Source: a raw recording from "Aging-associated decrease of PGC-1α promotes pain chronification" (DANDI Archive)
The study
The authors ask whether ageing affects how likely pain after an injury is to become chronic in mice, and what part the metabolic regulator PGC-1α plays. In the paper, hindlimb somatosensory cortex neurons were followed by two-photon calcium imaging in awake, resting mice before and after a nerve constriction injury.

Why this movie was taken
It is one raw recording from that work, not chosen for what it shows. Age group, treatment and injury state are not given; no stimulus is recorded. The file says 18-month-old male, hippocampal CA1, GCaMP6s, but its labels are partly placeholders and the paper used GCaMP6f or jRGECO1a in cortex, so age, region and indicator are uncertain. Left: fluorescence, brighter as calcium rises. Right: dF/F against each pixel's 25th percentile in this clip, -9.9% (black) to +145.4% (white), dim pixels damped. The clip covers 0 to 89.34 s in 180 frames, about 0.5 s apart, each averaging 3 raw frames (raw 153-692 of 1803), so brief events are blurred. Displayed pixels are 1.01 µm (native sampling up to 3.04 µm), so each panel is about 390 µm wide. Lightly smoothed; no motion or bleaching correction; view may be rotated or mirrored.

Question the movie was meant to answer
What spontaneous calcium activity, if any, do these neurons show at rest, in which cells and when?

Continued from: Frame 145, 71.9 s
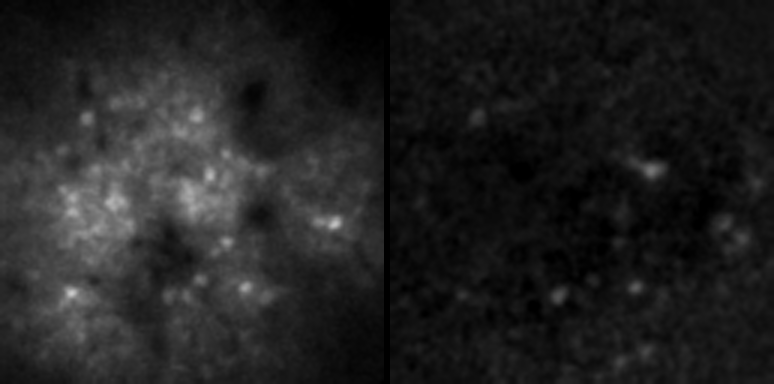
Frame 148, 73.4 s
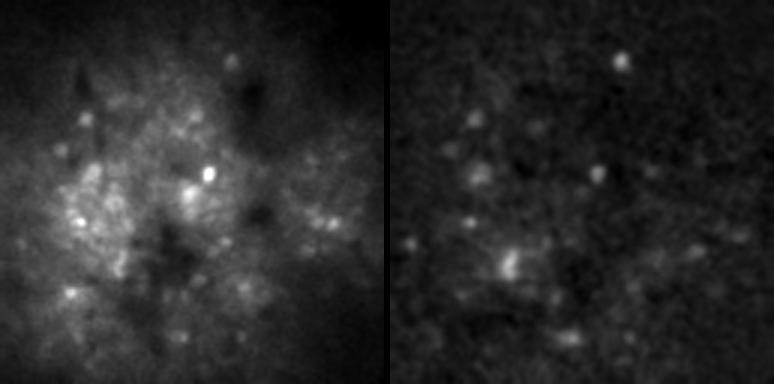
A near-quiet point gives way to another broad partial co-activation, this time weighted to the left side. At 72.4 s the lower-central and lower-field neurons and the elongated signal right of the central row are still clearing calcium, and little else is raised. By 72.9 s two places in the left cluster brighten amid haze, as a cell at the far left peaks and then starts to fade. At 73.4 s the neuron above the upper vessel, a central neuron, the isolated upper-left cell and a bottom-field cell join. The upper-left cell had faded first, so it probably fired a new bout.

The central neuron is now the brightest in raw fluorescence but only moderate in dF/F, so its baseline is high. At the cluster's lower edge, a blur sharpens into a two-lobed body, perhaps two touching neurons or a soma with a dendrite. Neuropil input preceding spiking could explain that order, but refocusing could too. The distant, compact onsets favour shared input over motion alone, while the right-hand cell stays near baseline.

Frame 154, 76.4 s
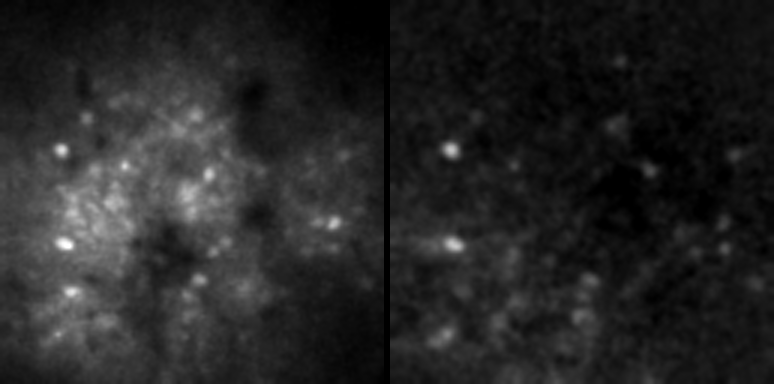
The left-weighted co-activation winds down, and after a few single-cell bursts the lower left is recruited again. The two-lobed body holds its calcium through 73.9 s, then clears slowly with both lobes fading together, which fits one neuron or two co-active ones. A diffuse rise between it and the centre is strongest at 73.9–74.4 s, after the body had already lit, as the neuropil reaches roughly 10–20% above baseline in most of the field. That weakens my suggestion that neuropil input led the spiking here, though a shift of about 1 µm may contribute.

An upper-left neuron, only faintly raised before, jumps at 74.4 s, peaks at 74.9 s and is still clearing at 76.4 s, consistent with a strong burst. In the right-hand group, a lower cell brightens at 73.9 s and fades as two small bodies appear at 75.4 s, one of them the right-hand cell's lower neighbour.

At 76.4 s the left-cluster neuron that fired near 3 and 32 s switches on again within one sample, and several lower-left and lower-central cells rise with it amid a local haze, while the centre stays at baseline. The tissue is almost still, so shared local input with neuropil activity is more plausible than movement.

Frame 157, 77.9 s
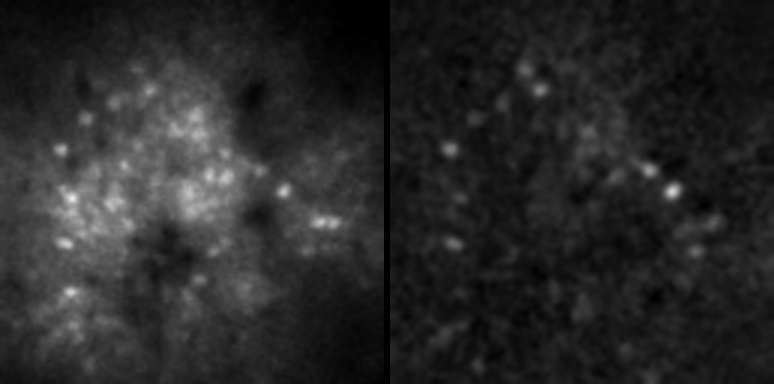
Firing leaves the left side and appears in two separate small groups, while the lower-left recruitment proves brief. The outer left-cluster neuron drops steeply by 76.9 s and then clears slowly, the upper-left neuron keeps decaying, and the lower-left and lower-central cells are mostly near baseline by 77.9 s.

In the upper field, one neuron begins to rise at 76.9 s and its close neighbour joins at 77.4 s. The first is dimming by 77.9 s while the second stays high, so it probably fired later or longer. Right of the central row, an already raised neuron strengthens at 77.4 s. The neuron beyond it is faint then, but the strongest in the field one sample later, consistent with a burst. A thin extension from the first of these could be a dendrite.

A lower right-hand cell peaks at 77.4 s and fades. Shared local input could explain the neighbouring onsets. The diffuse central rise at 77.9 s follows them, again weakening the idea that neuropil input regularly leads, though refocusing may contribute.

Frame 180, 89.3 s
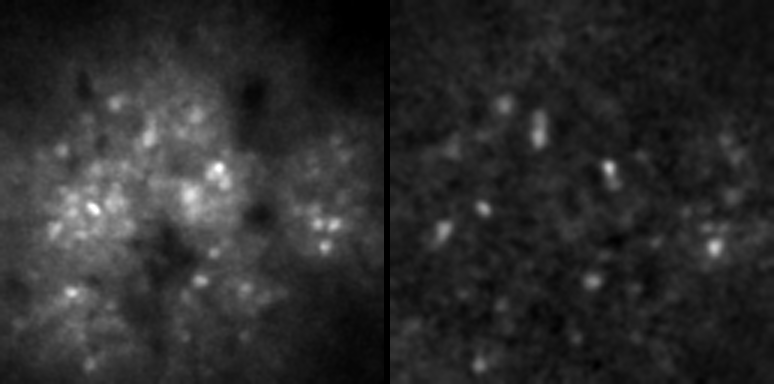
Activity swings to the right and lower field, falls to a near-quiet spell, then returns as scattered co-activation. At 78.4–78.9 s the right-hand cell's lower neighbour, the lower-central neuron and an elongated upper-middle body brighten within about 1 s, and the right-hand cell itself rises modestly, its first clear signal since about 50 s. The neuron right of the lower-field neuron follows at 79.9 s and the lower-field neuron at 80.4 s, while the left cluster stays mostly quiet. Most have dimmed by 81.9 s, but the lower-field neuron declines only gradually until about 86 s, slowly enough to suggest some continued spiking.

At 83.8–84.8 s few cells stand out, and the tissue shifts by about 2 µm, which probably causes the streaky background. One cell below the central row then peaks near 85.3 s, and a left-cluster neuron fires strongly by 87.3 s and is clearing by 89.3 s.

At 87.8–88.8 s the lower-central neuron, an elongated body beside the central pair and an outer left-cluster cell switch on within about 1 s, as the neuropil brightens by about 10% across the field. An elongated upper-middle signal and a lower right-hand cell follow by 89.3 s. Shared input is possible. Across the clip, somatic activity stays sparse and shifting, with partial co-activations but no frame in which most cells fire together.

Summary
When these neurons spike, calcium enters and brightens the indicator, then clears over seconds, so each cell reports recent firing. The resting network stayed sparsely active, and its active set kept changing. The right-hand cell was raised almost from the start, highest from about 12 to 26 s, and then fell silent by about 51 s, apart from a modest rise near 79 s. Its touching lower neighbour fired repeated bouts throughout. The isolated upper-left cell fired near 1, 8, 50, 56 and 64 s, and the lower-central neuron at the start and near 8, 18, 20, 39, 66, 79 and 88 s. The central pair rose together near 9 and 19 s, but later each member also fired alone. Scattered co-activations recurred at about 2–3, 16–17, 20–21, 32, 36, 40, 73 and 88 s. Between the cells, the neuropil brightened across the field by roughly 10% for 1–2 s, for example near 3, 12.5, 19, 40, 43 and 74 s, often as cells switched on.

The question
The movie answers this partly. Spontaneous calcium activity is clearly present, in compact, probably somatic sources across the left cluster, centre, lower field and right-hand group. It appears as single-cell transients, sustained bouts and partial co-activations. At most about a quarter of roughly 100 bright spots are raised in any frame, so no event recruits most cell bodies, although the neuropil does rise field-wide. Onsets are known to about 0.5 s. Spike counts, firing order within a sample, cell types and brief events cannot be resolved. Tissue shifts of 2–4 µm near 10, 33–36 and 84 s limit weak or diffuse signals there, and the clip cannot address ageing, injury or PGC-1α.

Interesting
First, distant neurons repeatedly brighten together while cells between them stay quiet, as at 40 s. Compared with time-shifted traces, onsets of all sizes cluster somewhat more than chance, but the strong ones alone do not. Part of the clustering may therefore be neuropil light leaking into the cell-body signals. Longer, faster recordings with neuropil subtraction and with pupil and movement tracking could settle whether a shared drive exists.

Second, the field-wide neuropil rises occur with little sideways tissue shift and tend to coincide with cell onsets rather than clearly lead them. In mouse visual cortex, shared neuropil fluctuations are coherent over at least 200 µm and far more correlated than cell bodies (PMC5519560), which fits this pattern. Laser or depth fluctuation could still contribute, although regional differences argue against a uniform change in light. Simultaneous field-potential recording or a structural marker would test it.

Third, the right-hand cell and its touching lower neighbour were both active early, and their signals rose and fell together in the first 45 s. Afterwards the neighbour kept firing while the right-hand cell stayed silent for nearly 30 s. Fading focus is unlikely, because the neighbour stayed bright. The right-hand cell may have lost a sustained drive or changed its excitability; the movie shows the switch but not its cause. Scattered light inflates the early similarity. Targeted electrical recording during imaging could separate these.

